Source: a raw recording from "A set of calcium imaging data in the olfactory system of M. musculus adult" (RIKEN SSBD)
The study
In vivo two-photon GCaMP imaging of the adult mouse olfactory system (sensory neuron cell bodies, their axon terminals in glomeruli, mitral/tufted cells), comparing activity during nasal airflow and during odors at several dilutions.

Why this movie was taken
It is one trial of a concentration series that also has other octylamine and 'Pna' (probably phenethylamine) dilutions and a blank. The mouse is living and tracheotomized, with artificial sniffing, one cycle per 0.6 s (inferred). Mitral/tufted cells express GCaMP3 (brighter when calcium rises); the signal is probably from their dendrites in glomeruli (inferred). Odor: octylamine 1:8100 (inferred from the file label). Both panels show the same 509 x 24 µm strip, 0.66 µm per pixel, enlarged 3x. Top: gray fluorescence, lightly smoothed. Bottom: dF/F against the mean of 37-42 s, 4 µm blur, detector offset not subtracted; black no change, red +30%, yellow +80%, white +150% or more, blue -25%, cyan -50%. 377 frames, 0.106 s apart, each the mean of 3 scans, cover 37.0 to 76.9 s of a 77 s recording. No motion or bleaching correction. Stimulus times are unknown.

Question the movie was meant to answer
Does the calcium signal along the strip change during a trial with dilute octylamine, and if so where, when and in which direction?

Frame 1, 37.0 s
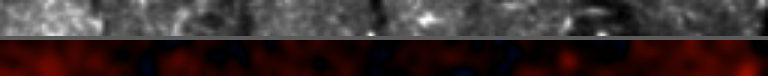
The strip crosses the olfactory bulb, where mitral and tufted cells carry the bulb's output to cortex. Each sends its apical tuft into, typically, one glomerulus, where it receives glutamate from sensory axons that share one odorant receptor. Periglomerular and short-axon cells inhibit those axons and the tufts, while granule cells inhibit the lateral dendrites, so an odor can raise a tuft's calcium or push it below its resting level. Airflow alone can also drive sensory neurons, partly through their mechanosensitivity, so artificial sniffing probably keeps this circuit rhythmically active before any odor arrives. Dilute octylamine, an amine, tests whether a weak input recruits a few glomeruli, suppresses others, or is lost in that ongoing activity.

At present the GCaMP3-bearing neuropil is near rest. Its resting fluorescence is patchy, with bright, textured stretches that are probably dendritic tufts, and dark gaps and rounded hollows that could be vessels or unlabelled cell bodies. Calcium signal sits slightly above the reference in much of the strip, most at its two ends, with a few small patches at or just below it. No glomerulus-sized domain stands out strongly. This mild, broad elevation could be one phase of the sniff cycle, spontaneous activity, or slight bleaching or tissue movement; one frame cannot separate these.

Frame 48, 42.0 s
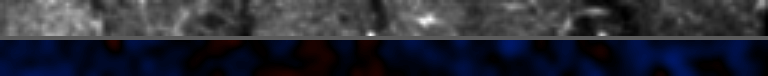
The mitral/tufted tufts cycle with every artificial sniff, and no domain settles into a lasting rise or fall. Calcium in the bright neuropil at one end of the strip climbs and drops every 0.60 s, by about 15% from peak to trough, and weaker swings of the same period run through the rest of the strip. The broad elevation at 37.0 s was one such peak, gone by 37.2 s, which rules out bleaching as its cause. A blank trial of the series shows the same rhythm, so airflow alone probably drives these glomeruli; sensory axons in about half of glomeruli respond to airflow in other work (PMC13116878).

The stretches share the period but not the exact timing or strength: the middle tufts peak about 0.06 s after the bright end, and single sniffs can favour one stretch, as at 41.1 s, when the middle is raised while the far end is low. Separate glomeruli with different airflow sensitivity and local inhibition could produce this. Sideways tissue movement at the sniff rate is below 0.1 µm, too small to explain it, though movement in depth remains possible. Because this interval defines the reference, its average is zero by construction; what it provides is the size of the swing that an octylamine response must exceed.

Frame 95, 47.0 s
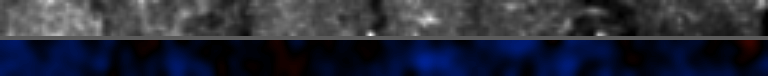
The tufts show no lasting octylamine response; their calcium keeps rising and falling once per sniff. The bright neuropil peaks at about 0.6 s intervals throughout, strongest at 43–44 s, when it reaches about +10–13%, and weaker by 46 s, at about +3–5%. The near-uniform low at 44.4 s is a shared trough, and the lows at 46.1 and 47.0 s also lie near troughs.

Sniffs are not equally effective in every place. The stretch beside the bright neuropil reaches about +15% at 43.6 s but only about +2% one sniff later, while the bright end stays strong, and the middle tufts barely rise on either. Airflow input or local inhibition probably varies from sniff to sniff and between glomeruli, riding on a rhythm that stays regular. Slower spontaneous activity or small movements in depth may modulate its size, but they cannot supply the period itself.

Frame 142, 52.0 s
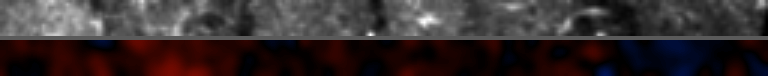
The tufts remain locked to the sniff, with no sign yet of octylamine. Calcium in the bright neuropil peaks every 0.6 s from about +2 to +8% and falls to about −6 to −10% between peaks; the lows at 48.7 and 51.1 s and the rises at 47.8 and 52.0 s are phases of this cycle. The blank trial keeps the same rhythm at these times, which supports airflow, not odor, as its source. Tissue movement in depth with each sniff could still add to it.

The stretch beside the bright neuropil, up to the first dark hollow, peaks highest, at about +10% at 48.5 and 49.5 s and +9% at 50.8 s, and drops back after each. It was also the strongest site at 43.6 s. Its glomerulus or glomeruli may receive stronger but more variable airflow-driven input. The tufts beyond the large hollow swing least regularly and are slightly low at 52.0 s while the rest is raised, so glomeruli do not respond identically to the same sniff.

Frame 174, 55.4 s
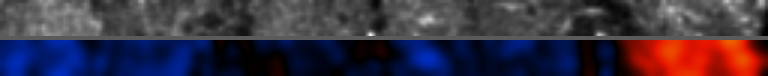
Mitral/tufted dendrites at the far end, beyond the large dark hollow, have switched on, the first change to clearly exceed the sniff swings. Their calcium averages about −3% at 55.25 s and +31% at 55.4 s, a jump within about 0.1 s, with patches near +45%. The raised stretch is about 90 µm long and sharply bordered at the hollow, which fits one glomerulus (median effective diameter 78 µm, PMC12686850), though this is not proven. The same fine processes brighten in place, so tissue movement is an unlikely cause. A similar jump occurs with stronger octylamine but not in the blank, so octylamine has probably reached sensory neurons whose axons converge here, releasing enough glutamate to depolarize the tufts and admit calcium.

Much of the remaining strip is low, but this is so far an ordinary sniff trough: the bright neuropil is at about −12%, no deeper than at 54.6 s, and it had returned to rest at 54.9 s. Its average has drifted down by about 4–5%, less than in the blank, so suppression by odor is not yet shown.

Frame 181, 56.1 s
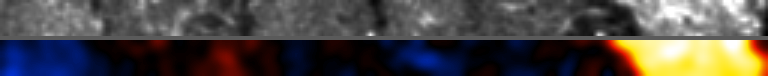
The octylamine response builds steeply in the far domain. Its calcium averages about +90% by 55.6 s, pauses, then climbs to about +116% by 56.1 s, with the hottest parts near +150%. Two bursts of glutamate from converging sensory axons, roughly one sniff apart, could explain the two steps; GCaMP3 does not fall between them, so tuft firing probably continues. The active territory keeps its slanted border at the large hollow and does not recruit the neuropil across it, which strengthens the single-glomerulus reading.

The bright neuropil at the opposite end misses the sniff peak due near 55.5 s, sinks to about −17% at 55.9 s, and recovers only to −10% by 56.1 s. A small patch in the middle also misses its peak, falling to about −15%. In the blank the bright neuropil instead rises to +10% at 55.6 s, so airflow alone does not account for its low. The same tufts are also held low at this time in phenethylamine trials that barely excite the far domain, so this domain need not be the source. Odor-driven inhibition arising elsewhere, or an altered airflow when the odor is switched in, could explain it. The stretch around the first dark hollow returns to about rest, so any suppression is selective.

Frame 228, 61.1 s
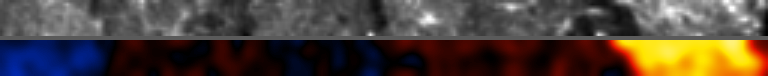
The octylamine response has become sustained and paced by the sniff. The far tufts average about +80% or more in most samples for five seconds, while sagging from peaks near +115% to peaks near +90%; the hottest parts fall from about +150% to about +115–120%. Receptor adaptation, presynaptic inhibition of sensory axons or a falling odor supply could explain the sag. On top of it, calcium ripples every 0.6 s, by about 10% at first and 15–20% later, and each rise leads the intervening tufts by about 0.1–0.15 s. Each sniff thus probably delivers a fresh odor-driven volley, arriving earlier in the cycle than the airflow response did here.

The bright neuropil at the opposite end still swings with the sniff, but its peaks reach only about −4 to −9%, below their earlier level near rest, and its swing is about half as large. It averages about −11%, against −7% in the blank and −15% with stronger octylamine, so a modest odor-linked suppression on a drifting baseline is likely. The middle patch is different: after about 57.3 s it swings above rest again, peaking near +10% at 57.4 and 58.0 s, so its suppression was brief.

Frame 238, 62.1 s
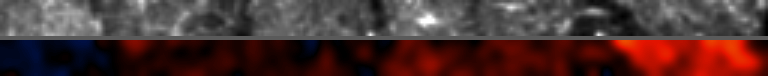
The octylamine response is stepping down sharply. Far-domain tufts make a last sniff-paced peak near +80% at 61.5 s, then fall from about +75% at 61.6 s to about +25% at 62.1 s, with the hottest parts near +40%. They lose two-thirds of their signal in half a second, with a time constant near 0.3–0.4 s, inside an unchanged border. This is far faster than the earlier five-second sag and fits GCaMP3's decay once firing drops. The other odor trials also fall near this time, in whichever domain the odor excited, so odor offset, about six seconds after onset, is the likeliest cause; gradual adaptation alone would not produce such a break.

The opposite-end tufts reach about −8% at their 61.5 s sniff peak and about −3% at the next, 62.1 s, after the far domain began to fall. Weaker inhibition or restored airflow drive could raise this peak, but it is still one phase of a cycle, not a recovery.

The intervening tufts peak at about 61.0, 61.6 and 62.1 s, one sniff apart, so airflow-locked drive continues. The last rise is the strongest, about +12% in the middle patch, perhaps with some rebound.

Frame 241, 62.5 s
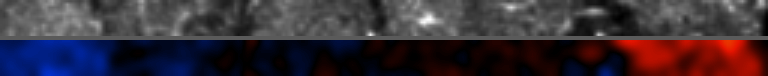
The strip passes from a sniff peak to the following trough while the far domain finishes its steep fall. The opposite-end tufts drop from about −3% to −12% over 0.3 s, a fall no larger than in earlier cycles, so their near-return to rest was one sniff peak and this low is the ordinary trough. It need not mean that inhibition outlasted the odor.

The intervening tufts lose their strong 62.1–62.2 s rise in the same trough. The stretch beside the bright neuropil is below rest by 62.4 s, while the middle falls from about +12% to +2% and stays marginally raised, perhaps a small rebound after the odor.

The far tufts reach a minimum of about +16% near 62.4 s and have already turned up to about +19% at 62.5 s, inside the same border. The fall therefore ends well above rest. Residual firing, driven by lingering odor or by sustained circuit activity, probably sets this floor.

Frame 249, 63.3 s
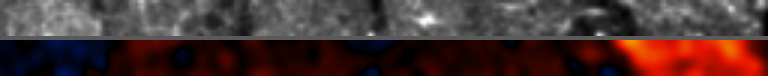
The far tufts are being excited again: their calcium rises from about +19% at 62.5 s to +36% at 63.1 s, with patches near +50%, then eases to +30% at 63.3 s. GCaMP3 decay cannot produce a rise, so new calcium must be entering. The larger step down near 62 s remains the likely odor offset; octylamine lingering in the nose, or rebound from inhibition that followed the peak, could re-excite the tufts at this lower level.

The intervening tufts peak at about 62.8 and 63.3 s with a trough at 63.1 s, one more sniff cycle. The opposite-end tufts follow, reaching about −6% and then −3% at their peaks and −14% at the trough, so airflow drive still reaches this glomerulus. The far tufts now run against this rhythm, highest when the others are lowest and easing as they rise. The opposition rules out a uniform brightness change; odor-driven input at another point in the sniff, or inhibition of the far tufts by airflow-driven neighbours, could produce it.

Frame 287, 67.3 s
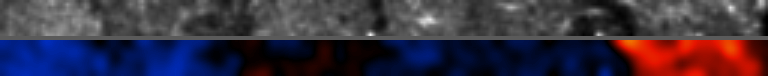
The octylamine-activated tufts have settled onto a second, lower plateau. Far-domain calcium averages about +30% for four seconds, ranging from +20 to +36%, with hot patches at about +40–50% inside the same border. GCaMP3 would normally decay well within that time, so the tufts probably keep firing, driven by lingering odor or by after-activity in the glomerular circuit. The blank shows no such plateau, while stronger octylamine leaves one of about +16% here.

The other tufts continue their sniff cycle. The opposite-end neuropil swings between about −14% and −7 to 0%, and the middle between about −7% and +5%, every 0.6 s, so the lows do not spread from one stretch to the next. Averaged over the cycle, the stretch beside the bright neuropil drifts down from about −2% to −6% and the rest changes by only a few percent, much as in the blank, so this drift cannot be credited to octylamine.

The far tufts still ripple in opposition, cresting when the others are lowest, which also argues against a uniform brightness change.

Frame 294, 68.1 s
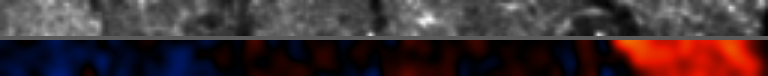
The mitral/tufted tufts are still cycling with the sniff rhythm. Across most of the strip, calcium rises from a trough at 67.3 s to about rest at 67.6 s, sinks again by 67.9 s, and recovers at 68.1 s. The two troughs are about 0.6 s apart, as airflow-locked drive predicts.

The opposite-end tufts join the swing, from about −14% up to −5%, down to −15% and back to −4%. They stay below rest even at their peaks, but the blank trial shows almost the same lowered baseline at this time. Slow adaptation of the airflow response, or another drift within each trial, is therefore a better explanation now than lasting suppression by octylamine.

The far tufts hold their plateau but ripple the other way, dipping to about +22% at 67.6 s and climbing to about +34%, with patches near +47%, at 67.9 s as the others fall. A uniform brightness change cannot explain that opposition. Odor-driven input arriving at another sniff phase could, as could inhibition recruited by airflow-driven neighbours, though local tissue movement remains possible.

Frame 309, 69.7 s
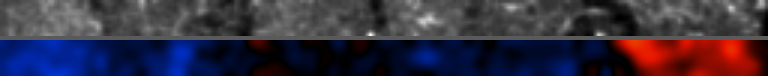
The octylamine-activated tufts lose calcium modestly, while the rest of the strip keeps cycling with airflow drive. Far-domain calcium averages about +24–29% until 69.1 s, then eases to about +16–20% at 69.5–69.7 s. It dims inside an unchanged border, with hot patches remaining along its two sides. Falling odor-driven input or adaptation could explain this, but calcium this far above rest means the tufts probably still fire.

The intervening tufts peak near 68.2, 68.8 and 69.4 s and sink near 68.5, 69.1 and 69.7 s, one sniff apart. The opposite-end tufts follow, reaching about −4, −2 and −4% at their peaks and about −12 to −15% in the troughs, an amplitude little changed from the preceding seconds. A narrow band beside the first dark hollow stays low throughout, but it is equally low in the blank, so slow drift or slight displacement at that edge explains it better than inhibition by octylamine.

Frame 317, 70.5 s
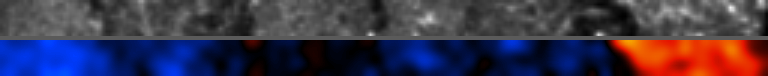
The sniff cycle appears to break, and the two ends of the strip part company. Calcium everywhere but the far domain makes a normal peak at 70.0 s, near −4% at the opposite end and about +5% in the middle. It then falls, and by 70.5 s, when the next rise should be well under way, the opposite-end tufts are still falling, to about −22%, deeper than any earlier trough. The middle patch sinks to about −12%. The blank trial breaks at almost the same moment with the same fall, so airflow probably stops here, removing the tonic sensory drive to these glomeruli; no odor or inhibition from the far tufts is needed.

The octylamine-activated tufts do the reverse. They hold about +18–20% until 70.1 s, then climb to about +36% by 70.5 s, with patches near +48%, inside the same border. In the blank this domain falls instead, so the rise depends on the earlier odor. Odor no longer flushed from the nose could raise their input, or loss of airflow-driven activity elsewhere could release them from inhibition.

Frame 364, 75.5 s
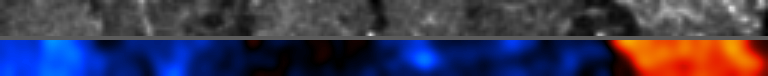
The sniff rhythm has disappeared, leaving the tufts in a steady state: the octylamine-activated domain excited, most of the remaining strip below reference. The opposite-end tufts reach about −25% by 71.0 s and then vary by less than 1%, with no 0.6 s swing left. The stretch beside them and the tufts before the large hollow settle at about −10 to −15%, while the middle beyond the first dark gap stays within a few percent of rest. The blank trial ends in the same state, at −27% in the opposite-end neuropil. Stopped airflow, and with it lost tonic input, is therefore the likely cause; the depth of each low probably measures how much that glomerulus depended on airflow.

The far tufts reach about +44% by 71.0 s and hold +41–49%, with patches near +60%, inside the same border. The same domain falls to −18% in the blank but rises to about +39% after stronger octylamine, so the earlier odor makes the difference. Odor retained in the nose or release from airflow-driven inhibition could keep them firing.

A cell-sized patch beyond the middle dark gap drops to about −20%, with its core near −30%, and stays there. It does the same in the blank, so it too probably loses airflow drive.

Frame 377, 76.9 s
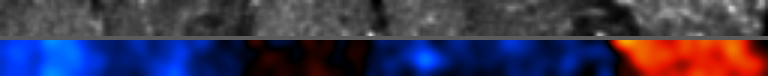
The tufts finish the recording in the same opposed state, without a sniff rhythm. Over more than two sniff periods the opposite-end tufts stay at about −26%, deepest parts near −35%, with no swing. Only the middle tufts drift slightly, from about −1% near 76.5 s to +2% at the end, too weakly and slowly to be airflow drive. The blank ends with matching lows, so stopped airflow, and with it lost tonic sensory input, is the likely reason; inhibition is not needed, though it is not excluded. The cell-sized patch also stays low, as in the blank.

The far tufts ease from about +42% to +34%, inside the same border. With no rhythmic drive left, their excitation no longer depends on each sniff; retained octylamine or sustained circuit firing could maintain it. Dilute octylamine thus probably excited one glomerulus from about 55.3 s, and that glomerulus has not returned to rest by the end. The late fall of the others belongs to the airflow and not to the odor.

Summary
Mitral/tufted cells carry the olfactory bulb's output, and each typically sends its tuft into one glomerulus, where sensory glutamate excites it and local interneurons restrain it. From 37 to 55 s, GCaMP3 calcium rises and falls every 0.60 s, by about 13% in the bright neuropil at one end and less elsewhere, with or without odor, so airflow probably drives it. At 55.3–55.4 s a sharply bordered, roughly 90 µm domain at the far end switches on. It averages about +90% by 55.6 s and +116% by 56.1 s, then ripples with each sniff while its peaks sag to about +80–90%. It falls within half a second near 62 s, then persists at about +20–35%.

The opposite-end tufts miss one sniff peak as the odor response begins, and their later peaks stay lower until the odor response ends. Near 70.3 s the sniff rhythm stops: these tufts fall to about −25%, while the far domain rises to about +45%. Both states last to 76.9 s.

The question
Yes. Calcium changes in place-specific directions. The far domain is the clear odor response: about −3% at 55.25 s, +31% at 55.4 s, +116% at 56.1 s, +25% at 62.1 s, about +30% to 67 s and +34% at the end. The blank trial shows no rise there, stronger octylamine repeats it, and phenethylamine instead mainly excites a different, middle domain, so attribution to octylamine is strong although stimulus times are unknown. Fine processes brighten in place and sideways movement is well under a micrometre, so movement cannot explain it.

The lows are mostly not octylamine responses. Those before 55.3 s are sniff troughs, and the slow drift and the deep lows after 70.3 s recur in the blank, probably as airflow stops. What remains is a modest odor-period suppression of the opposite end, averaging about −11% against −7% in the blank. Depth movement is not excluded, and all percentages are understated because detector offset remains.

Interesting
1. The far domain stays active for 15 s after its sharp fall, and brightens again when the sniff rhythm stops, as it does after stronger octylamine; in the blank it darkens. Retained odor no longer flushed away, or release from airflow-driven inhibition, could explain it. I am confident of the effect, not the cause. Stopping airflow at different times while measuring nasal odor and imaging sensory axon terminals would separate them.

2. The far domain changes its timing. Before odor it swings with the other tufts; during odor it leads them by about 0.1–0.15 s; after the fall it runs opposite to them. Odor and airflow may drive one glomerulus at different points in the sniff. Confidence is high for the timing, low for the mechanism. Recording nasal pressure would fix the phases.

3. The opposite-end tufts skip a sniff peak as odor arrives, here and in phenethylamine trials that barely excite the far domain, but not in the blank. Inhibition from other glomeruli, or an airflow change at odor switching, could do this. Confidence is moderate for the event, low for the cause. An odorless switch with matched flow and local GABA-receptor block would test it.

